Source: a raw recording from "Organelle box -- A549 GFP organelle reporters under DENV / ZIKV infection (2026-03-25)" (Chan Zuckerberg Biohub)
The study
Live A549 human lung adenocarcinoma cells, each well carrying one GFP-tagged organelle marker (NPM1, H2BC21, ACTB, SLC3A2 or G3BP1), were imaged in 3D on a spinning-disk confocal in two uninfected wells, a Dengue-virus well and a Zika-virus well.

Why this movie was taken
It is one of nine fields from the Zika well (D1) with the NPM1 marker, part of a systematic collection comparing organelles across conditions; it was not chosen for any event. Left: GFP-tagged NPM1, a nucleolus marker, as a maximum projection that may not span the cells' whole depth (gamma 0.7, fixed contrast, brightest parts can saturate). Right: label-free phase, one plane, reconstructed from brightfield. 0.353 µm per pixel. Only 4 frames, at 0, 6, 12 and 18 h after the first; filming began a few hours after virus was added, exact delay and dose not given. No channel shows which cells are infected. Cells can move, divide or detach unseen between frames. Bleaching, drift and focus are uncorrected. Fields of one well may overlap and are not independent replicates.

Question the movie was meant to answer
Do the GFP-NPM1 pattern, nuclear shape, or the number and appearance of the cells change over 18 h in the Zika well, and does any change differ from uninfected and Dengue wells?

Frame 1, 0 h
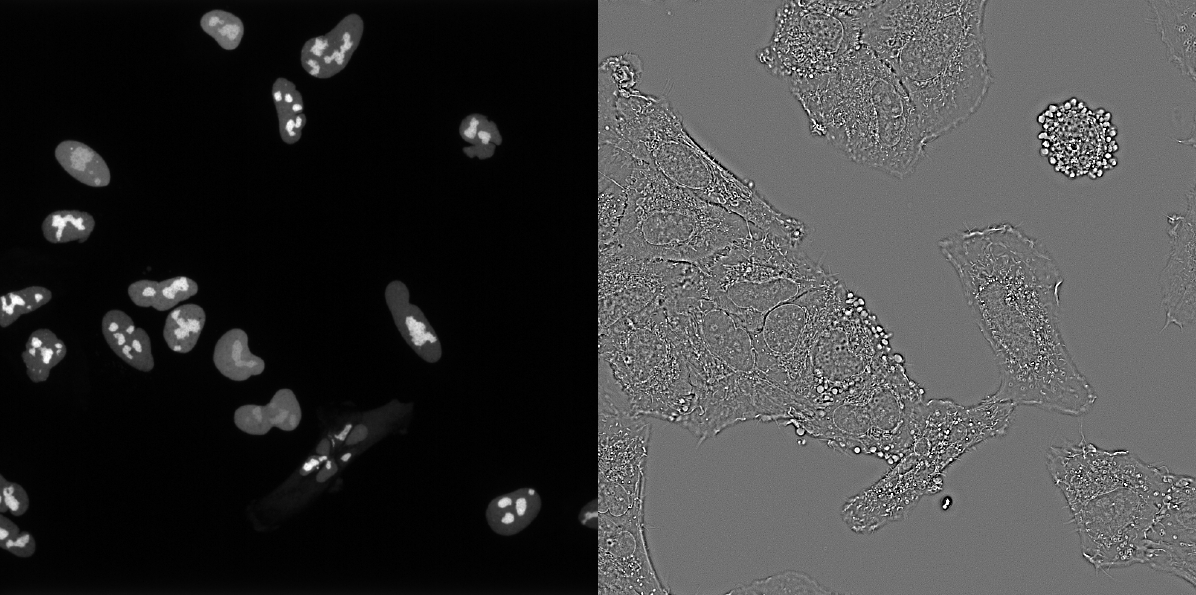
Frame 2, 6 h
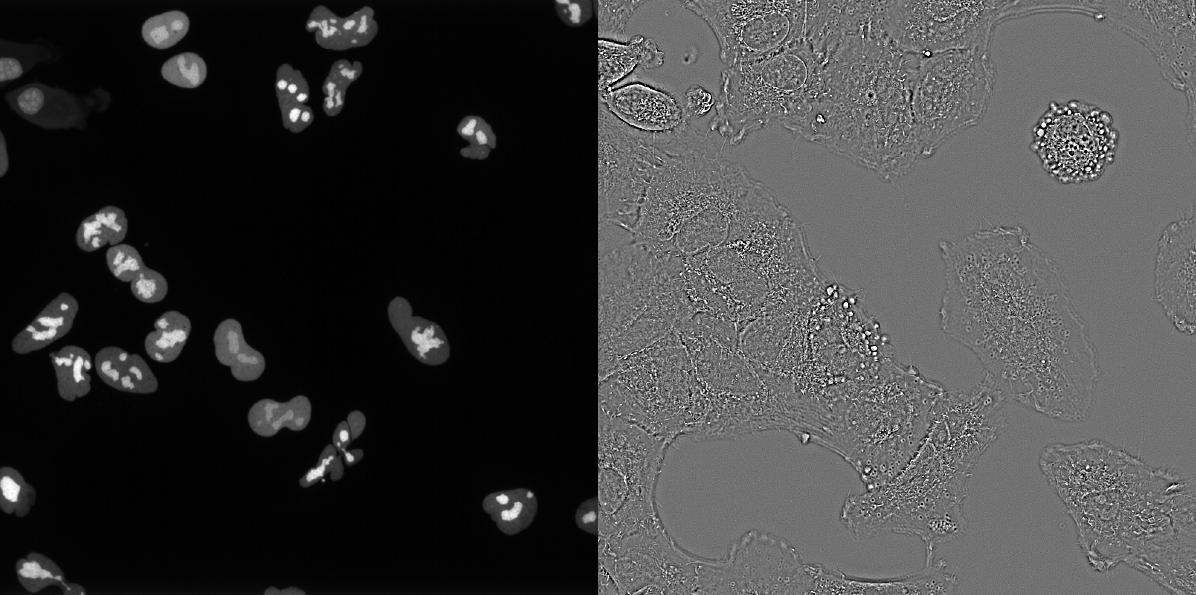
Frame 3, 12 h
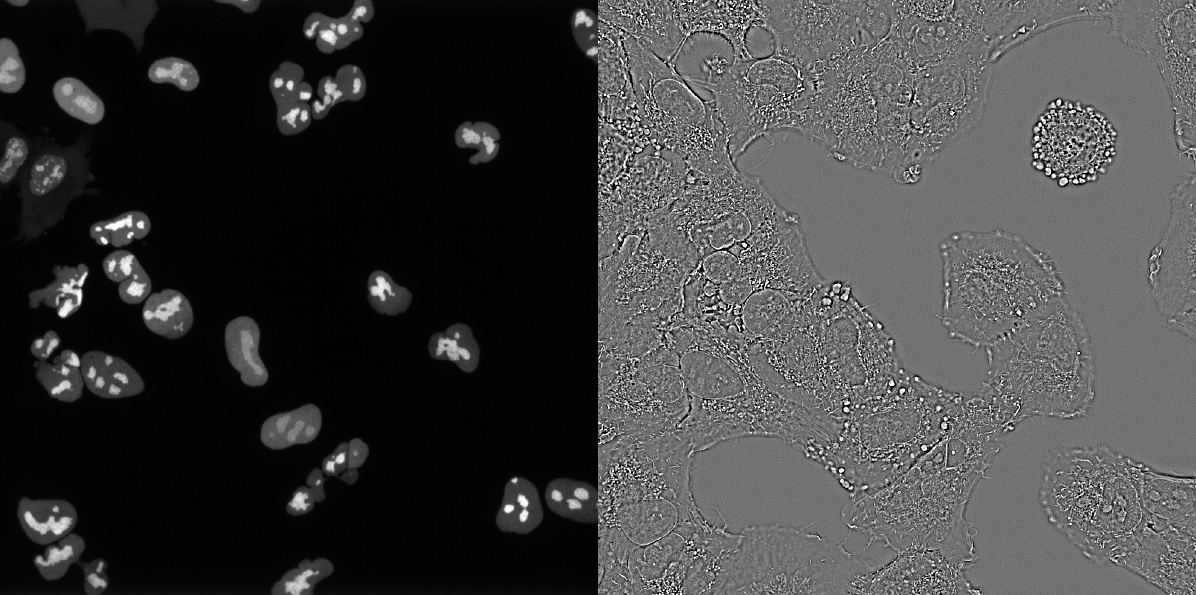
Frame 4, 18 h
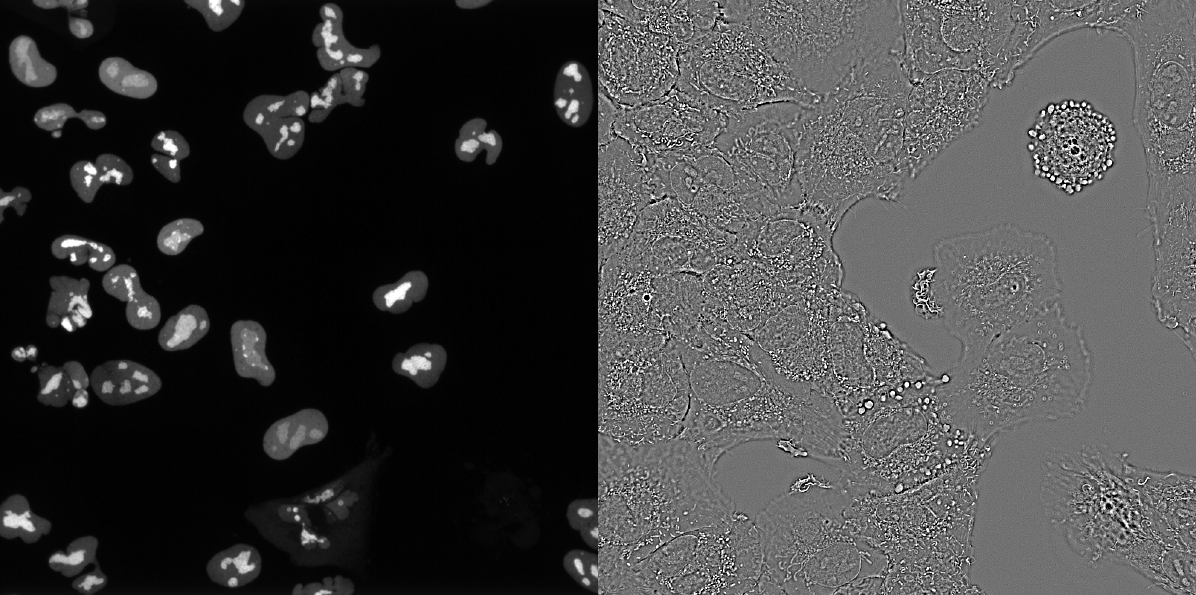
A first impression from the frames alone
Nuclei become deeply indented or lobed late while NPM1 stays in bright nucleoli. Seen: about 3 of 16 measurable nuclear outlines were clearly concave at 0 h and about 11 of 25 at 18 h, yet most of these nuclei keep strong nucleolar NPM1. The notes' wider comparison found a rise in both virus wells and little in the uninfected fields. Nuclear shape and nucleolar state are therefore changing independently, which argues against general nucleolar stress as the cause. Known: Zika and Dengue reorganise ER beside the nucleus, and Zika can bend the nucleus (PMC8699624). Inference: a juxtanuclear viral compartment or altered cytoskeleton pushes into the nucleus. Crowding and abnormal division remain possible, and each virus is a single well.

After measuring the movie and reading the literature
More lobed nuclei in Zika and Dengue fields
At the last frame 27 of 72 scored nuclei in three Zika and Dengue fields were deeply notched or lobed, against 6 of 59 in three uninfected fields, but lobed nuclei also occur without virus and at the start, and nothing shows which cells are infected.

No channel marks infected cells, each virus is one well, and the 3D stack is not available, so a virus cause cannot be tested here. The one test of a virus-specific compartment came out against it: granular cytoplasm is enriched in nuclear notches equally in virus and uninfected fields (1.18 in both).

What is seen is narrower. The shapes are real: dumbbells, C-shapes, hearts and clefts in GFP, several matching the outline in phase. Partly blind scoring gives 4 of 15 deeply lobed nuclei at 0 h and 12 of 24 at 18 h in this movie. This is close to the reader's count, but alone it is within chance (p=0.19), and with mild indentation included 11 of 15 were already irregular at 0 h.

Across fields, 27 of 72 nuclei in three virus fields were deeply lobed at 18 h, against 6 of 59 in three uninfected fields; solidity agrees (0.925 against 0.960) and did not differ at 0 h. One uninfected field of similar density had 0 of 26, so density alone is a poor explanation. Other numbers weaken the claim. The other Zika field (5 of 19, median solidity almost unchanged) overlaps one uninfected field (3 of 15). Two virus fields started at 4 of 15 and 4 of 17. Scored nuclei are not replicates of wells.

At 18 h deep-lobed nuclei keep as much nucleolar NPM1 contrast as other nuclei (6.9 against 6.0), which argues against gross nucleolar dispersal. The 4 deep nuclei at 0 h had lower contrast (1.9 against 5.75, p=0.32), and saturation limits the measure.

Nuclei that could be linked between frames crossed into and out of the lobed class equally in this movie (2 and 2), with no net inward deformation, though the linker misses strongly changing nuclei. Division and migration between six-hour frames remain a live alternative. Maximum projection can merge overlapping nuclei or fill notches; it is unlikely to make the whole difference, because all wells were imaged alike.

The nearest paper opened, PMC8699624, reports concave bean-like nuclei beside the Zika viroplasm in glioma cells by 24 h, with Dengue slower. In A549, Zika replication vesicles gather on one side of the nucleus (PMC13288479). These make a virus effect plausible, but here Dengue is about as lobed as Zika and many nuclei are multi-lobed. The dataset record reports nothing on this.

Verdict: more lobed nuclei in these three virus fields than in these three uninfected ones, on a background of naturally irregular A549 nuclei. A known flavivirus effect is the leading, unproved cause; well differences are nearly as likely. Viral antigen staining in replicate wells would decide.

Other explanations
1. Well or field differences (clonal lobed islands, seeding, medium; about 33%). For: one well per virus; main 4/15 and DENV_3 4/17 already deep at 0 h against 1/32 in controls; ZIKV_7 5/19 overlaps uninf1_5 3/15; lobed nuclei cluster in islands, also uninfected. Against: ZIKV_7 starts at 0/15; controls come from two wells.
2. Abnormal division and turnover (about 15%). For: bridges, paired nuclei, a fragmented-nucleus cell from 0 h, no net shift in linked nuclei; Zika disturbs mitosis in neural progenitors (PMC5180086, abstract only). Against: linking is biased; bridged nuclei also occur in controls.
3. Crowding or migration (about 9%). For: weak negative solidity-neighbour correlation in several fields, strongest in uninfected uninf2_1 (rho -0.71). Against: dense uninf2_5 stays smooth; DENV_3 rho is +0.12.
4. Projection or segmentation artefact (about 3%). A maximum projection can merge overlapping or stacked nuclei into a false lobed shape, and it can also fill real notches. Several outlines match the single-plane phase image and the difference survives three adaptive thresholds, so it is unlikely to make the whole difference. Six-hour sampling does hide turnover. Gamma and fixed contrast do not create notches.

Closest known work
Nearest, PMC8699624 (opened, passages): Zika-infected SNB19 glioma cells, nucleus typically distorted into a concave bean-like shape beside the toroidal viroplasm at 24 h; similar DENV-2 viroplasms mature at 48 h. Same: virus, concavity, timing. Differs: fixed glioma cells with viral and ER staining. What is left as new is small: live A549 cells, multi-lobed shapes, and NPM1 contrast in the same nuclei, all without proof of infection. Its Figure 1 caption covers the ER and viroplasm time course that the text cites for this shape; I did not see the figure.
PMC13288479 (opened, passages): Zika/West Nile replication vesicles cluster on one side of the nucleus in A549 with vimentin and microtubule cages; no nuclear-shape measurement in the passages read.
PMC10754076, PMC13517270, PMC9640912, PMC12713146 (opened by word search only): no match for the nuclear-shape words.
PMC10308086 (opened, passages): excess lamina allows varied, wrinkled nuclei in partly spread cells without virus.
PMC8534263 (abstract only): lobed, indented nuclei in MDCK cells after ZO-2 loss.

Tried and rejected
Fixed grey thresholds: merged neighbours and cut dim nuclei; replaced by adaptive outlines. Expression level as the cause: within virus fields brightness did not predict solidity (rho 0.04 at 18 h), but in uninfected fields it did (rho 0.46), so it is not fully dismissed. Phase texture in the notch as a sign of a viral compartment: same ratio in controls. Saturated-pixel fraction as the nucleolar measure: mostly zero; replaced by contrast. Frame-to-frame tracking: few links and biased, used only as weak evidence.

